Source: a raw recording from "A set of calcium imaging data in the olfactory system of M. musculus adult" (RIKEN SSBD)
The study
The authors use in vivo two-photon GCaMP imaging in adult mice at several levels of the olfactory system (sensory neuron cell bodies, their axon terminals in glomeruli, and mitral/tufted cells) to compare activity during nasal airflow and during odors.

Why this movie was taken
It is one of a series of short scans of the dorsal olfactory bulb in an anesthetized mouse, recording ongoing activity with no odor listed. The purpose of the series is not stated. GCaMP3 (brighter when calcium rises) reports mitral/tufted cell dendrites in glomeruli; individual glomeruli are not labelled. Both panels show the same 509 x 56 µm strip, 0.66 µm per pixel. Top: fluorescence in gray, fixed contrast, lightly smoothed. Bottom: dF/F against the whole-movie mean, 5 µm blur, detector offset not subtracted; black no change, red to yellow to white increases, blue to cyan decreases. Because the baseline is the movie's own mean, colours show relative change only. 120 frames, 0.061 s apart, 0.0 to 7.3 s. No motion or bleaching correction. Sniff times and airflow condition are unknown.

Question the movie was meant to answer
Does calcium in mitral/tufted dendrites change over time without a listed odor, and if so where and with what timing?

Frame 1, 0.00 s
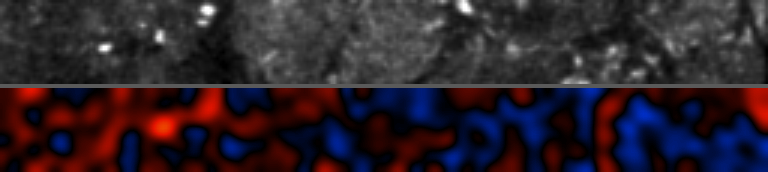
Mitral and tufted cells are the output neurons of the olfactory bulb. In mouse, each typically sends one apical dendrite into a single glomerulus, where its tuft receives glutamate from the axons of sensory neurons sharing one odorant receptor. Periglomerular and short-axon cells shape that input. Sensory neurons can also respond to airflow itself, and external tufted cells can burst on their own, so tufts may be rhythmically active without odor. Calcium enters with synaptic drive and spikes. GCaMP3 releases calcium with a half-time near 0.13 s at body temperature (PMC4630588), so it blurs single spikes but can follow a breathing rhythm. The recording asks whether such ongoing activity appears here, and whether neighbouring glomeruli share its timing.

Two broad, finely textured territories side by side around the strip's middle are probably glomeruli filled with interwoven tufts. The dark gaps around them probably hold vessels or unlabelled cells; the compact bright spots could be somata, thick dendrites cut across, or unusually bright debris.

No glomerulus stands out as active yet. Calcium is slightly above its movie mean over much of the left third, most strongly at one compact bright spot, and mixed or lower farther right. Most patches are about as small as the blur and ignore the glomerular outlines, so much of this is probably noise. One frame cannot separate resting calcium from differences in GCaMP3 expression.

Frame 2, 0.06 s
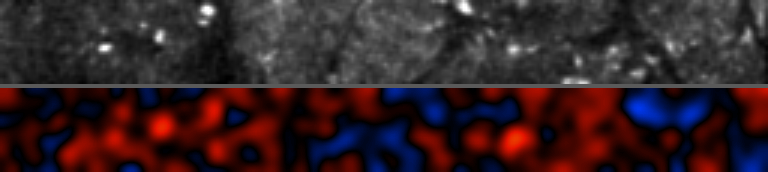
No glomerulus has clearly switched on. The two large tuft-filled territories still carry a mixture of small rises and falls, so their dendrites show no shared calcium transient yet. Just right of the middle, tissue that was mostly below its mean is now mostly slightly above it. Synaptic drive could begin to raise calcium in 61 ms, but GCaMP3 would report only the start of that rise, and a change this weak could equally be frame-to-frame noise. It would need to keep growing over the next few frames to count as dendritic activity.

Two rises do follow structure: the strongest persistent one, in the left third, sits on a compact bright spot, and a new one to the right of the middle coincides with another that has brightened. These may be somata or thick dendrites with raised calcium, but slight tissue movement, uncorrected here, would also change the signal at such sharp objects.

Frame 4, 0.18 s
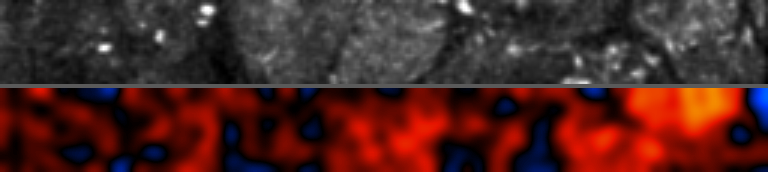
The first convincing dendritic calcium transient begins in a glomerulus near the right end. Its tufts go from below their mean to clearly above it within one frame, by 0.12 s, and stay up at 0.18 s, with the rise largely filling a textured territory between dark gaps that also brightens in the raw fluorescence. Such a shared onset suggests that many tufts are driven together, probably by sensory axons, by bursting external tufted cells, or both; the movie cannot separate these.

By 0.18 s a second glomerulus follows, the right-hand one of the large pair: its dendrites were mostly below their mean one frame earlier and now rise across the territory. Its left-hand neighbour stays weak and mixed, so adjacent glomeruli differ in timing or drive. Axial movement could contribute, but the compact spots at left hold their position and brightness.

The compact spot right of the middle dips but stays above its mean, by roughly a tenth to a fifth, so its rise is not simply one-frame noise. Raised calcium in one soma or dendrite is possible, as is a slight focus change there.

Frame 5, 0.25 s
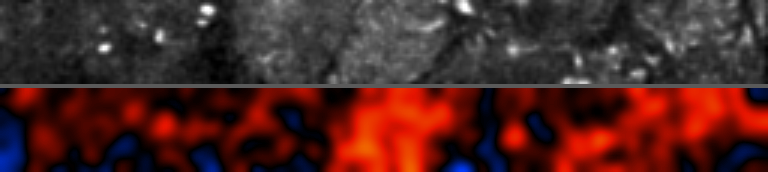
The right-hand glomerulus of the large pair is now in a clear calcium transient. Its tufts, only patchily raised one frame ago, rise further and together across almost the whole territory, to about 22% above their mean, which supports the earlier reading of a real onset. The rise stops sharply at the dark seam facing the left-hand neighbour, whose dendrites remain weak and mixed. Such confinement fits the anatomy: tufts sharing one glomerulus receive common sensory input and can also excite one another through glutamate spillover and gap junctions, while the neighbour's tufts are driven by axons with a different receptor. It also makes a general shift in focus or laser power an unlikely cause.

The right-end glomerulus rose first and is now weaker, though still well above its mean, so the two are staggered by about one frame. Its loss of roughly a quarter to a third of the rise in 61 ms is close to what GCaMP3 allows at body temperature (PMC4630588), so calcium clearance is a sufficient explanation, though noise or movement could add to it.

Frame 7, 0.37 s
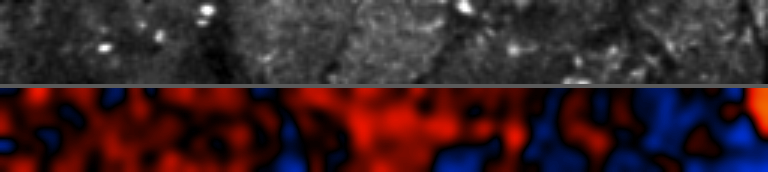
The two active territories now separate in time. In the right-hand glomerulus of the large pair, tufts hold their raised calcium through 0.31 s and have only partly fallen by 0.37 s, still clearly above their mean, while the left-hand neighbour stays weak and mixed. That gradual decline suits a dendritic transient in which drive has eased and calcium is being pumped out and buffered, with GCaMP3 unbinding it slowly.

The right-end territory drops faster, to near its mean by 0.31 s and just below it by 0.37 s. Its bright processes and the fainter texture between them lose similar fractions of their signal, which fits one glomerulus full of tufts dimming together better than sharp objects sliding out of focus. The fall is quick for GCaMP3, but the movie mean need not be this tissue's rest, so a transient riding on incompletely cleared calcium could fall this steeply. Movement in depth remains possible.

The far edge, across a dark seam, does the reverse: it dipped as the right-end tufts rose and peaks at 0.31 s, about 0.12 s after them. It may belong to another glomerulus driven later; a local shift would look similar.

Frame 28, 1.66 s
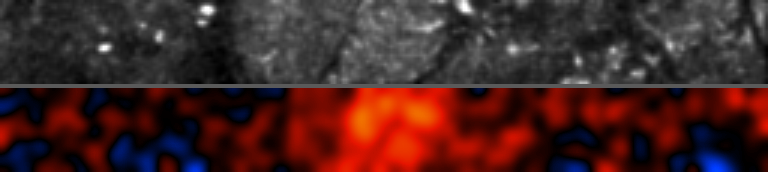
The right-hand glomerulus of the large pair fires again and again: two further calcium transients follow the one that faded by about 0.5 s. Its tufts rise together at 0.92 s, peak at 0.98 s and relax by about 1.25 s. They dip below their mean from 1.41 to 1.53 s, rise at 1.59 s and peak at 1.66 s. All three peaks reach about 22 to 23% above the mean, so each volley probably recruits the tufts to a similar degree, by sensory input, external tufted bursting or both. The peaks are 0.7 s apart.

The left-hand neighbour stays flat at 0.98 s. At 1.66 s it rises weakly, mostly near the shared seam, which could be weak activation or out-of-focus light from the active tufts.

The right-end territory is rhythmic, rising about every 0.35 s, and each transient in the large glomerulus begins one or two frames after such a rise starts. Only every second rise is followed, so these tufts appear to answer alternate cycles of a shared rhythm. Breathing in resting or anesthetized mice runs at 2 to 4 Hz and drives calcium in tufted cells without odor (PMC7378796), so the rhythm is probably respiratory.

The compact spot right of the middle stays raised until about 0.9 s, then returns to its mean.

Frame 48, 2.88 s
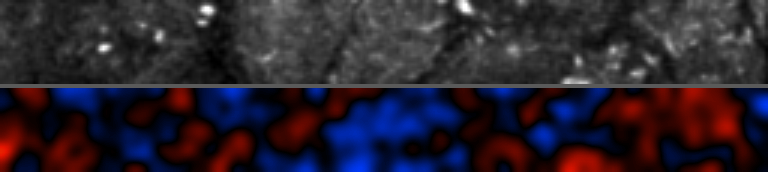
The tufts of the right-hand glomerulus in the large pair clear their strong transient by about 1.9 s and then respond more weakly. After dipping below their mean to 2.21 s, they rise together at 2.27 s, reach about 7% above it at 2.33 s and settle by 2.46 s. This comes about 0.67 s after the previous peak and again follows a right-end rise by a frame, so the alternate-cycle timing continues with weaker drive. The rise is also less confined, spreading into tissue on the right. At 2.64 to 2.76 s the tufts rise only faintly and patchily, and at 2.88 s they are mostly below their mean. Being below the mean need not signal inhibition, because that baseline includes the transients. The left-hand neighbour stays weak and mixed.

The right-end tissue keeps swinging, high at 1.90, 2.27 and 2.58 s, low between, and rising again at 2.88 s. Reversal within two or three frames does not exclude calcium: tufts driven every third of a second never clear fully, so GCaMP3 need lose only part of its signal between volleys. The far edge again lags by about two frames, as a differently timed glomerulus might; movement cannot be excluded.

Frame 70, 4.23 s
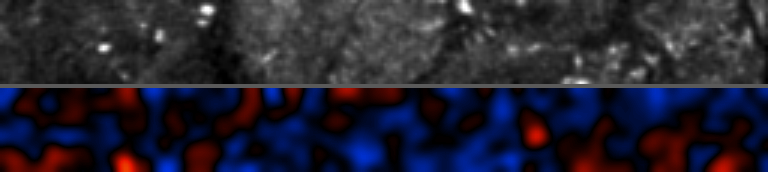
Two small structures show lasting, separate calcium signals while the large glomeruli are quiet. The first lies at the right margin of the right-hand glomerulus of the pair, at the strip's border: it rises from 3.01 s, reaches roughly 50% above its mean by 3.25 to 3.38 s, and is still partly raised at 3.7 s. The second, a short process between the large pair and the right-end tissue, jumps at 3.75 s to about 40% above its mean and stays up through 4.23 s, more clearly visible in the raw fluorescence. Each outlasts a full right-end cycle, and they peak at different times, so neither frame noise nor one shared focus shift explains both. Prolonged firing in a single dendrite or small juxtaglomerular cell is probable, though local drift remains possible.

The right-hand glomerulus of the pair makes no strong transient. Its tufts rise only about 3% above their mean near 3.0 and 3.7 s and faintly near 4.05 s, so the alternate-cycle response has lapsed. Its left-hand neighbour stays mixed.

The right-end tissue keeps its rhythm of roughly 0.34 s, with peaks weakening from 3.31 to 3.99 s, as if each cycle now drives it less.

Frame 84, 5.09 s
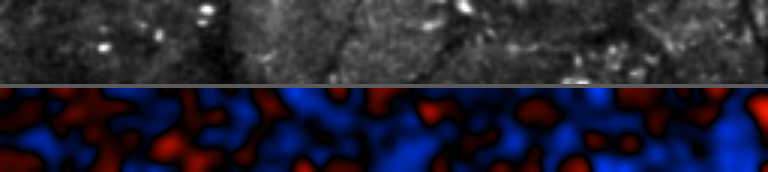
The right-hand glomerulus of the large pair fires another, weaker calcium transient. Its tufts lie below their mean at 4.60 s, rise at 4.66 s, peak about 10% above it across most of the territory at 4.72 s, remain raised mainly in one half at 4.78 s, and are near their mean from 4.85 s. The onset again comes one frame after a right-end rise starts. It comes about 2.4 s after the last comparable event, close to seven right-end cycles, so the tufts skip many cycles yet keep the same timing when they respond. Shared drive below threshold on most breaths would explain this. The left-hand neighbour rises only weakly.

At this glomerulus's right margin, a small bright process rises with the tufts, eases at 4.85 s, then climbs on its own to about 37% above its mean at 5.03 s and stays up at 5.09 s. One dendrite may be driven longer than the rest, or focus may shift slightly there.

The right-end tissue swings from low at 4.85 s to strongly high at 4.97 s and back near its mean by 5.09 s. The small process raised at 4.23 s has faded by about 4.7 s, which argues against a lasting drift.

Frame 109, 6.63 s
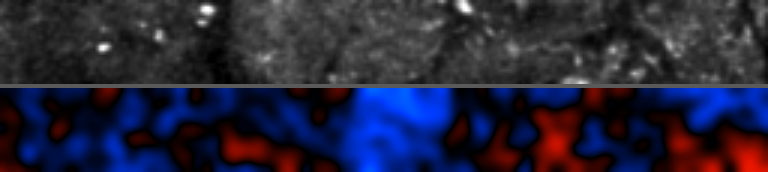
The right-hand glomerulus of the large pair fires a further clear transient and then falls to its deepest low. Its tufts rise from well below their mean at 5.34 s, peak about 19% above it at 5.40 s and fade by about 5.65 s. The rise fills the territory and stops at both margins, with the left-hand neighbour flat and the tissue to the right falling, so a broad focus shift cannot explain it. It follows the previous transient by about 0.67 s, two right-end cycles. The small process at the right margin, still raised through 5.27 s, rises to about 43% with the tufts and is back near its mean by 5.7 s.

The tufts lie mostly below their mean from 5.83 s, deepening to about 10 to 13% below from 6.39 to 6.63 s. The left-hand neighbour, far left and middle are also 2 to 3% low, so slow bleaching or drift contributes some of this. The larger, confined part probably reflects calcium cleared with little new drive; periglomerular inhibition could deepen it, but the movie cannot show this.

The right-end tissue still swings about every 0.34 s, high at 6.32 s, low by 6.56 s and recovering at 6.63 s.

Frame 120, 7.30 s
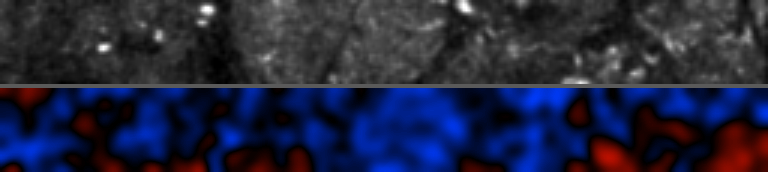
The right-hand glomerulus of the large pair makes one more, smaller rise before the recording ends. From its deep low, its tufts climb to about 5% above their mean at 6.75 s, a gain of some 17%, and are near the mean again by 6.87 s. The rise comes one frame after the right-end high at 6.69 s, like the earlier transients, so a weak volley is probable. This time the left-hand neighbour also rises, by about 5% above its mean, so the drive may be shared more widely, although a slight focus change could contribute to so broad an event.

The tufts then settle slightly below their mean to 7.12 s and are lower from 7.18 to 7.30 s. Tissue to the right falls at the same time, in step with the right-end swing, so this last dip is not specific to the glomerulus.

The right-end tissue completes another cycle, low at 6.93 s, high at 7.05 s and low by 7.24 s.

Overall, the movie supports intermittent activity without a listed odor in one glomerulus, probably rhythmic activity in the right-end one, and only weak changes in the left-hand neighbour. Without sniff times, the drive remains unknown.

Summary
Mitral and tufted cells receive sensory input through dendritic tufts in glomeruli. Synaptic drive and spikes admit calcium, GCaMP3 brightens, and the signal fades as calcium is cleared. Because tufts in one glomerulus share sensory axons and local coupling, they can rise together while a neighbour stays quiet.

Here, the right-hand glomerulus of the large pair fired repeatedly. Strong transients peaked at 0.25, 0.98, 1.66 and 5.40 s, each about 19 to 23% above the mean; weaker ones peaked at 2.33, 4.72 and 6.75 s. Its tufts reached their deepest low at 6.39 to 6.63 s. The left-hand neighbour rose only weakly.

The right-end territory alternated throughout, every 0.34 s (2.9 Hz). The swing fills a bounded, textured territory, scales bright processes and fainter texture alike, and barely touches bright spots farther left. Another strip of the same field shows glomeruli swinging at the same rate. Breath-locked calcium is therefore more likely than movement; mice at rest or anesthetized breathe at 2 to 4 Hz, and tufted cells follow breathing without odor (PMC7378796). Movement in depth is not excluded. Signal over the whole strip falls by about 7%, so bleaching or drift lowers the late frames.

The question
Largely answered. Calcium in mitral/tufted dendrites very probably changes without a listed odor in the right-hand glomerulus of the pair. The best evidence is at 0.25, 0.98, 1.66 and 5.40 s, when the rise fills the territory and falls off at its margins. The right-end territory probably shows rhythmic calcium at 2.9 Hz. The timing is linked: all seven transients begin one or two frames after a right-end rise starts, but most cycles are skipped. The first four onsets fall on every second cycle; later gaps are about seven, two and four cycles. The movie cannot say whether airflow, external tufted bursting or another input drives them, because sniff times are missing and movement is uncorrected.

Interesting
1. The large glomerulus keeps a fixed phase of the 2.9 Hz rhythm but answers only some cycles. Breath-linked drive may often stay below threshold, or inhibition and slow recovery may enforce alternate cycles. Confidence is high for the locking, low for its cause. Record respiration, and block or impose nasal airflow.

2. Adjacent territories differ: the left-hand neighbour is nearly flat during the strong transients, and the far edge peaks about 0.12 s after the right-end tufts. Different receptor input or inhibition could set each glomerulus's drive and phase; movement could still explain the edge. Confidence is moderate for the difference, low for its cause. Image sensory axons and tufts together with a calcium-insensitive marker, then block glutamate receptors.

3. Small structures brighten separately for several tenths of a second: one at the strip's border from 3.0 s, a short process from 3.75 s, and one at the active glomerulus's right margin that outlasts its tufts from 4.97 s. Single dendrites or juxtaglomerular cells may fire for longer, or focus may shift locally. Confidence is low to moderate. Volumetric imaging with sparse, two-colour labelling would separate these.

